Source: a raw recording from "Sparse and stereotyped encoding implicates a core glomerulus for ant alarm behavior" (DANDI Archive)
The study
The authors image odour-evoked calcium signals in the antennal lobe, the brain's first smell centre, of living clonal raider ants (Ooceraea biroi). They ask how alarm pheromones are represented across its glomeruli and how alike this is between individuals.

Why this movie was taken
It is one of many recordings in which ants receive alarm pheromones, general odorants or paraffin oil (negative control). This worker, 98-104 days into adulthood and from the unilateral alarm pheromone set, received the alarm pheromone 4-methyl-3-heptanol (12%) from 2.3 to 7.3 s. GCaMP6s (brighter when calcium rises) is expressed in olfactory sensory neurons, whose axons end in the glomeruli. Right antennal lobe, up lateral, right anterior, though the picture may be rotated or mirrored. Two-photon, 40 volumes about 1.2 s apart, 0-47.18 s; pixels 0.385 µm. Each frame is a maximum projection of 8 planes (35-140 µm deep, 15 µm apart), so depth is lost. Left: fluorescence, dim planes brightened. Right: largest rise (dF/F) among the planes over the first two volumes, black 0% or less to white +150%; falls are not shown. Sideways shifts were corrected per plane; remaining movement or depth drift can cause speckle, patches or bright edges on the right.

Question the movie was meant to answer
Does fluorescence in the antennal lobe change around the odour stimulus, and if so where, when and for how long?

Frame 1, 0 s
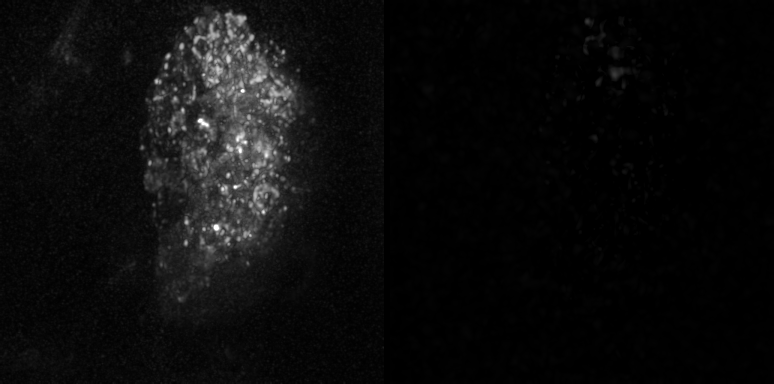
The olfactory sensory neurons of this ant are at rest, their axon terminals packed into the right antennal lobe and waiting for odour. Each neuron runs from the antenna to the brain, and in ants those expressing the same odorant receptor are thought to converge on one glomerulus, with roughly 500 glomeruli in this species. There they contact projection neurons, which carry the signal to higher centres, and local interneurons, which shape it; neither is reported here. When an odorant opens receptor channels, spikes reach the terminals, calcium enters through voltage-gated channels, and GCaMP6s brightens. The experiment asks which glomeruli 4-methyl-3-heptanol recruits, and for how long.

Resting GCaMP6s already outlines the lobe as an elongated mass of puncta and small rings, probably terminals clustered around glomeruli, though projecting eight planes overlays separate ones. The terminals are faint toward one end, which could mean sparser or deeper innervation, and the few intense spots may be calcium-loaded or indicator-rich axons rather than odour-driven ones.

No glomerulus shows a clear rise. Weak flecks and a small patch near the nominally lateral end remain, but this volume is half of its own baseline, so they reflect only slight differences between two pre-odour volumes: spontaneous activity or small movement.

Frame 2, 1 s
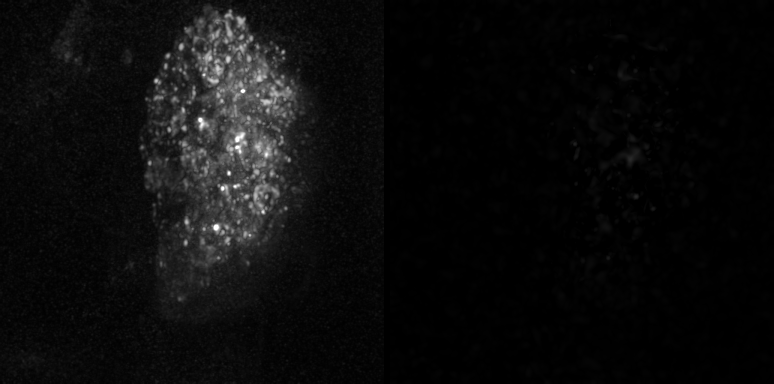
The sensory neurons are still at rest, about a second before the pheromone arrives, and no glomerulus has begun a clear response. The faint patch near the nominally lateral end has gone, and an even weaker, diffuse one lies near the middle of the lobe. Because these two volumes together form the baseline, a spot that rises in one must fall in the other, so this swap shows only how much the resting signal varies.

Part of that variation is probably the brain itself shifting in depth, since muscle contraction and haemolymph pumping can move it in a living ant. Several intense puncta change outline, and one appears near the centre, while the ring-shaped terminal cluster nearby keeps its form; a small depth shift would bring different slices of the axons into view. Spontaneous firing could add to it, but two volumes cannot separate the causes. A real odour response should exceed this flicker, fill a glomerulus and persist across volumes.

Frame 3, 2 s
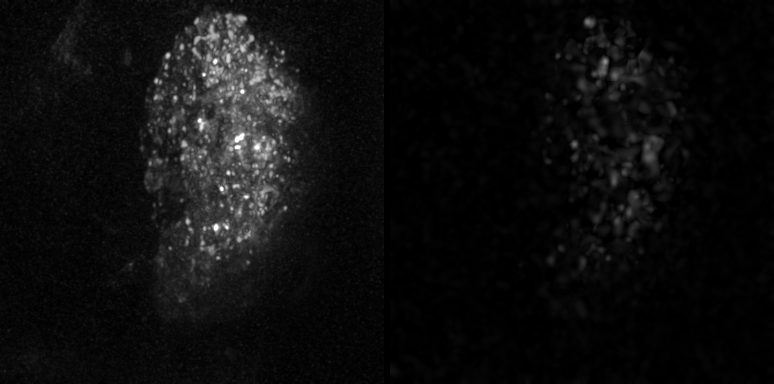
The lobe has probably shifted in depth just as the pheromone is due, so an odour response cannot yet be separated from movement. Weak to moderate rises appear across most of the lobe as many small flecks. At the same time, the ring-shaped terminal cluster that held its form a second ago loses its outline, and many bright puncta are replaced by others. Calcium entry should brighten terminals without rearranging them, so different slices of the axons have probably come into view. The ant may have moved, perhaps startled by the airflow or the odour, but that is a guess.

The valve opens at 2.3 s, about when this volume is taken, so the first receptor-driven spikes could contribute, though odour delivery and GCaMP6s both add delay. The best candidates are a larger, more continuous patch on the nominally anterior side, where terminals also brighten, and a compact one nearer the lateral end. If either is a responding glomerulus, it should strengthen and stay in place while the flecks change.

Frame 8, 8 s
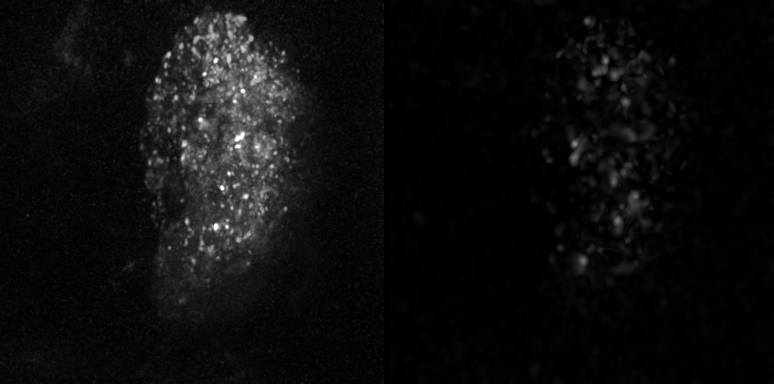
The pheromone has come and gone (the valve shut at 7.3 s) without a strong, lobe-wide calcium response, but one tiny group of terminals follows its timing. Between the lobe's middle and its lateral end, a punctum a few µm across is near rest at 5 s, jumps by 6 s, peaks near 50% at 7 s and is only slightly dimmer at 8 s. Its resting fluorescence brightens too while neighbouring puncta keep their places, so calcium entry explains it better than movement. The lag is plausible: a related study of this species measured response peaks roughly 4-8 s after odour onset (PMC11265976). Still, one punctum is far less than a glomerulus.

Other rises are less clear. A posterior pair of spots steps up with the shift and then strengthens, and a compact patch near the medial end builds from 4 s. The anterior patch fades while odour is still on, so it was either a brief, adapting response or movement; the one near the lateral end holds its place but weakens. Many flecks also stay put, so persistence is a poorer test than I suggested: a lasting depth shift from baseline would do the same. A ring of terminals at the posterior edge fades but keeps its outline, which fits falling calcium or bleaching at least as well as drift.

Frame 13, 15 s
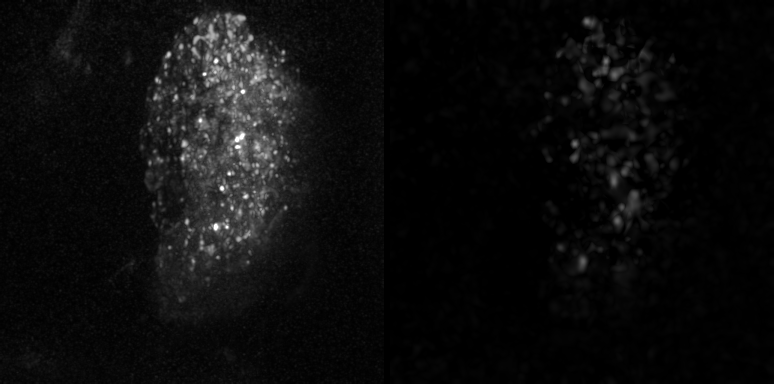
The sensory terminals are settling rather than launching a delayed response: by 15 s, nearly 8 s after the valve shut, no new glomerulus has lit up. The punctum that rose with the odour now decays, from about 50% at 7 s to about 30% at 10-11 s and about 10% by 15 s, and its resting fluorescence falls with it. Calcium being pumped out as firing stops, stretched by slow GCaMP6s unbinding or lingering odour, would look like this, so the case for a weak local response grows.

The other candidates decay less cleanly. The posterior spots dim only partly, while the compact patch near the medial end peaks at about 10 s, then weakens and levels off. A cluster of flecks between the lobe's middle and its medial end barely changes, and a spot at the lateral tip has stayed nearly level since the shift, apart from small dips. Many flecks dip around 12 s and recover. Sites that step up with the shift and then hold suit a lasting depth offset with small movements better than pheromone clearance.

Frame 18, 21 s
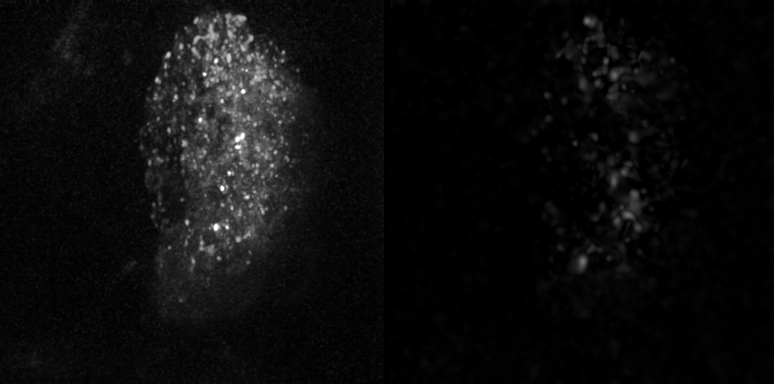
The sensory terminals now part ways instead of returning to rest together. The odour-timed punctum is back near baseline by about 17 s. The two spots left from the posterior candidate fade almost to baseline by 18-21 s, some 11-14 s after the valve shut. Calcium clearance could explain the posterior loss, but so could slow drift; the view of the lobe shows no sign of settling back toward its first two volumes. Many weak rises across the middle of the lobe thin out too, partly because the whole lobe has dimmed by about a tenth, probably through bleaching.

The compact medial patch does the opposite: it dips, then recovers and is at least as bright at 21 s, so its weakening by 15 s was probably fluctuation, not decay. The cluster between the lobe's middle and medial end also strengthens, gaining a brighter spot at about 18 s. Rises growing this late fit no simple relaxation after odour. Local depth drift is possible, since the cluster changes shape while most resting puncta hold their places; lingering odour or spontaneous firing could also do it. The medial patch is now a weaker candidate for a pheromone response.

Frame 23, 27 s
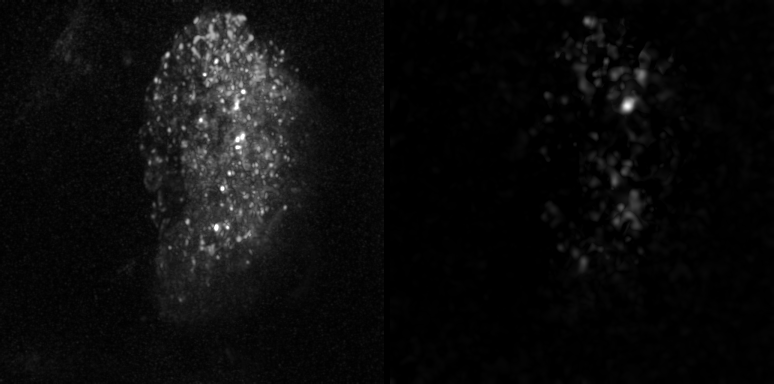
One small group of sensory terminals, between the lobe's middle and its lateral end, switches on strongly about 17 s after the valve shut, within about 2 µm of the punctum that rose and decayed with the odour. It is at rest at 23 s, up by nearly half at 24 s, climbs steeply by 25 s and is brighter still at 27 s, making it the strongest rise so far. The resting fluorescence roughly doubles at the same place while most neighbouring puncta stay put, so local calcium entry explains it better than the whole lobe shifting depth, though a bright axon drifting into a plane is not excluded. A climb over three volumes suits GCaMP6s accumulating calcium during a burst of spikes. The delay argues against direct drive by the pheromone; spontaneous firing is my best guess, and a late odour trace is possible. If these axons burst without odour, their smaller rise during it may have been chance.

A weaker spot further toward the lateral end also strengthens. The compact medial patch dims by 27 s, while the cluster beside it persists, so these terminals do not change together.

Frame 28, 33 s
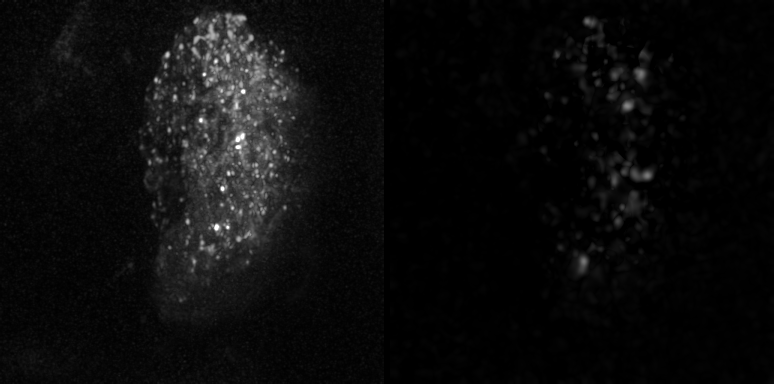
The terminals that came on strongly after the odour are now quieting, while a different set comes on. The strong spot between the lobe's middle and its lateral end fades from 27 to 31 s, then levels off above baseline, and its resting fluorescence dims too. A rise over three volumes followed by a slower fall in a fixed place fits a burst of spikes ending, calcium being pumped out and GCaMP6s releasing it. That strengthens the case for a real calcium event.

Near the middle of the lobe, on the nominally anterior side, a crescent appears faintly at 30 s and brightens through 33 s, about 23 s after the valve shut. Its brightest terminals also gain about a quarter in resting fluorescence. They may line part of a glomerulus and be taking up calcium, but a small local depth shift could also draw such an edge. The medial patch, dim at 27 s, regains its strength by about 30 s. These staggered changes look more like spontaneous activity plus drift than one shared pheromone response.

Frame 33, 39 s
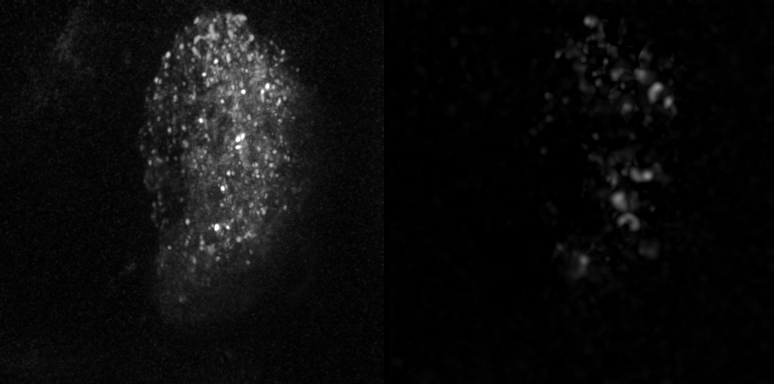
Several small groups of sensory terminals now come on one after another, about 28 to 32 s after the valve shut. A compact patch between the lobe's middle and its medial end jumps up at 35 s, peaks by about 36-38 s and starts to dim. Toward the lateral end, on the nominally anterior side, a faint ring at 35 s strengthens into a bright arc with a companion spot, and resting fluorescence brightens there too. A separate arc appears beside the compact patch only at 39 s.

In honeybees, sensory terminals line the outer shell of each glomerulus, so the arcs may be parts of single glomeruli taking up calcium. Their different start times, while most puncta hold still, fit local activity better than whole-lobe movement. Independently firing neurons should not light a glomerulus together, so a shared trigger such as stray odour, or a burst in a few branching axons, is possible. The earlier spot keeps fading, while the mid-lobe crescent merely persists.

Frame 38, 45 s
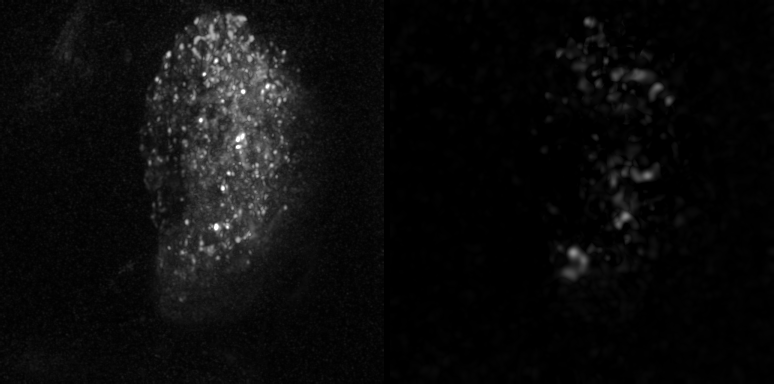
Small sets of sensory terminals keep turning on and off separately, even 38 s after the valve shut. The compact patch between the lobe's middle and its medial end dims gradually from 40 to 45 s. The arc beside it is almost gone by 44 s, a fall that suits a brief burst ending, with calcium cleared and GCaMP6s slowly releasing it. A differently shaped spot then appears there at 45 s, bright in the resting fluorescence too: perhaps a second burst in some of the same terminals or their neighbours, though a single volume cannot exclude a depth shift.

At the medial end, the original patch sinks to its lowest level at 42 s and partly recovers, while terminals about 5 µm away come on from 40 s and are brightest at 45 s, so that together they form a curved cluster. These may line part of a glomerulus. Resting fluorescence at the new spot rises by more than half, so calcium entry is plausible, but it is faint there, so small depth changes also give a large dF/F. Such a late start separates them from the pheromone. The mid-lobe crescent hardly changes; a lasting depth offset could hold it up, but so could sustained firing, since in this ant's trial with 6-methyl-5-hepten-2-one a glomerulus stays raised for over 30 s.

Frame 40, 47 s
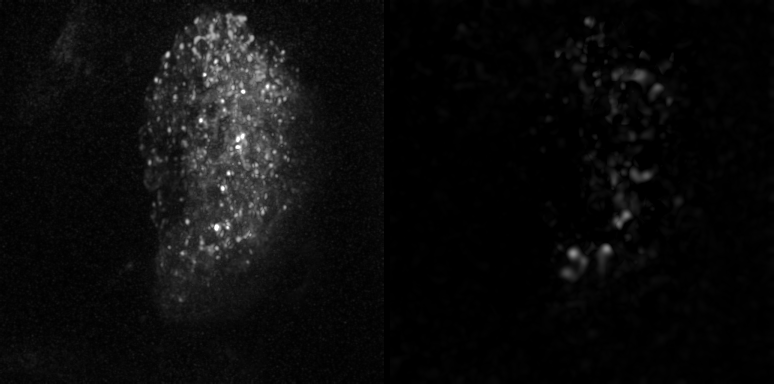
Another small set of sensory terminals comes on abruptly beside the medial cluster, on its nominally anterior side, about 39 s after the valve shut. It is absent at 45 s, bright at 46 s and about a third dimmer by 47 s, with a tail that could be part of an axon branch. Its resting fluorescence roughly doubles as a new round punctum while its neighbours stay put. A short burst of spikes could load these terminals with calcium between volumes, though a bright axon slipping into the plane remains possible. The recording ends before its decay can be followed.

The medial cluster and the lateral arc stay raised, as does a dimmer mid-lobe crescent, so the lobe ends away from its starting baseline. Across the recording, the strongest rises came well after the pheromone, at different times and places. During the odour, one punctum rose and decayed with plausible timing, but it later fired more strongly without odour; the other early candidates were mixed with movement. This trial therefore shows at most a weak, very local response to the pheromone and no convincing activation of a whole glomerulus, though one hidden by movement and the two-volume baseline cannot be excluded.

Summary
Olfactory sensory neurons carry odour signals from the antenna to glomeruli in the antennal lobe. Receptor-driven spikes open calcium channels in their terminals, and GCaMP6s brightens. Projection neurons and local interneurons are not reported here.

At 0-1 s the terminals were at rest, with only baseline flicker. At about 2 s, as the pheromone was due, many terminals changed appearance together and a ring of them lost its outline, so the brain probably shifted in depth, and scattered weak rises followed. Against that background one punctum, between the lobe's middle and its lateral end, rose at 6 s, peaked near 50% at 7 s and was back near baseline by 17 s. A posterior pair of spots faded by about 21 s, while a medial patch fluctuated.

From 24 s, small groups of terminals came on at different times: one at almost the same place as the punctum (peak 27 s, about 120%), a mid-lobe crescent (30-33 s), a compact patch and lateral arc (35-39 s), and two sites around the medial patch (40-46 s). Several brightened in resting fluorescence while neighbours held still, and some faded over seconds, as calcium events would. Others persisted, through sustained activity or drift.

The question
The movie answers this partly. Fluorescence does change, but no whole glomerulus shows a convincing pheromone-locked response. The best candidate is the single punctum, which rises about 3 s after the valve opens and decays over roughly 10 s. It is weak evidence: the same place fires more strongly at 24-27 s, and it stays flat in a second trial of this pheromone in this ant. The other early rises begin with the shift, and that second trial repeats both the shift and much of their pattern, anterior patch included, so movement probably explains most of them. The posterior spots end about 40% below their starting fluorescence, and the medial patch never simply decays. By contrast, this ant's trial with 6-methyl-5-hepten-2-one, which had little movement, lit up whole glomeruli, so the preparation can show clear responses. The strongest rises here are local and late (27, 39 and 47 s). A masked response remains possible, because the baseline is two volumes, movement coincides with onset, and falls are hidden.

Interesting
1. Separate groups of terminals brighten roughly 17-39 s after the valve shuts. They could reflect spontaneous firing, lingering odour or a delayed change in the ant's state. I am fairly sure that some are calcium events, but unsure of the cause. Long recordings without odour and with paraffin oil, alongside a calcium-insensitive marker, would help.

2. Several late rises form crescents or arcs. In honeybees, sensory axons branch mainly in the outer part of a glomerulus (PMC4148592), so terminals may load calcium along part of such a shell, or drift may expose one edge. My confidence is low. Single-plane stacks, faster imaging and a glomerular counterstain could separate these.

3. Terminals rearranged at about the time the odour was due, and did so again in the second trial of this pheromone but not with 6-methyl-5-hepten-2-one. The ant may have moved in reaction to the pheromone or the airflow, or the preparation may settle as recording starts. I am fairly sure of the shift, but a guess is all I have for its trigger. Filming the body during pheromone, air-only and no-stimulus trials would test it.

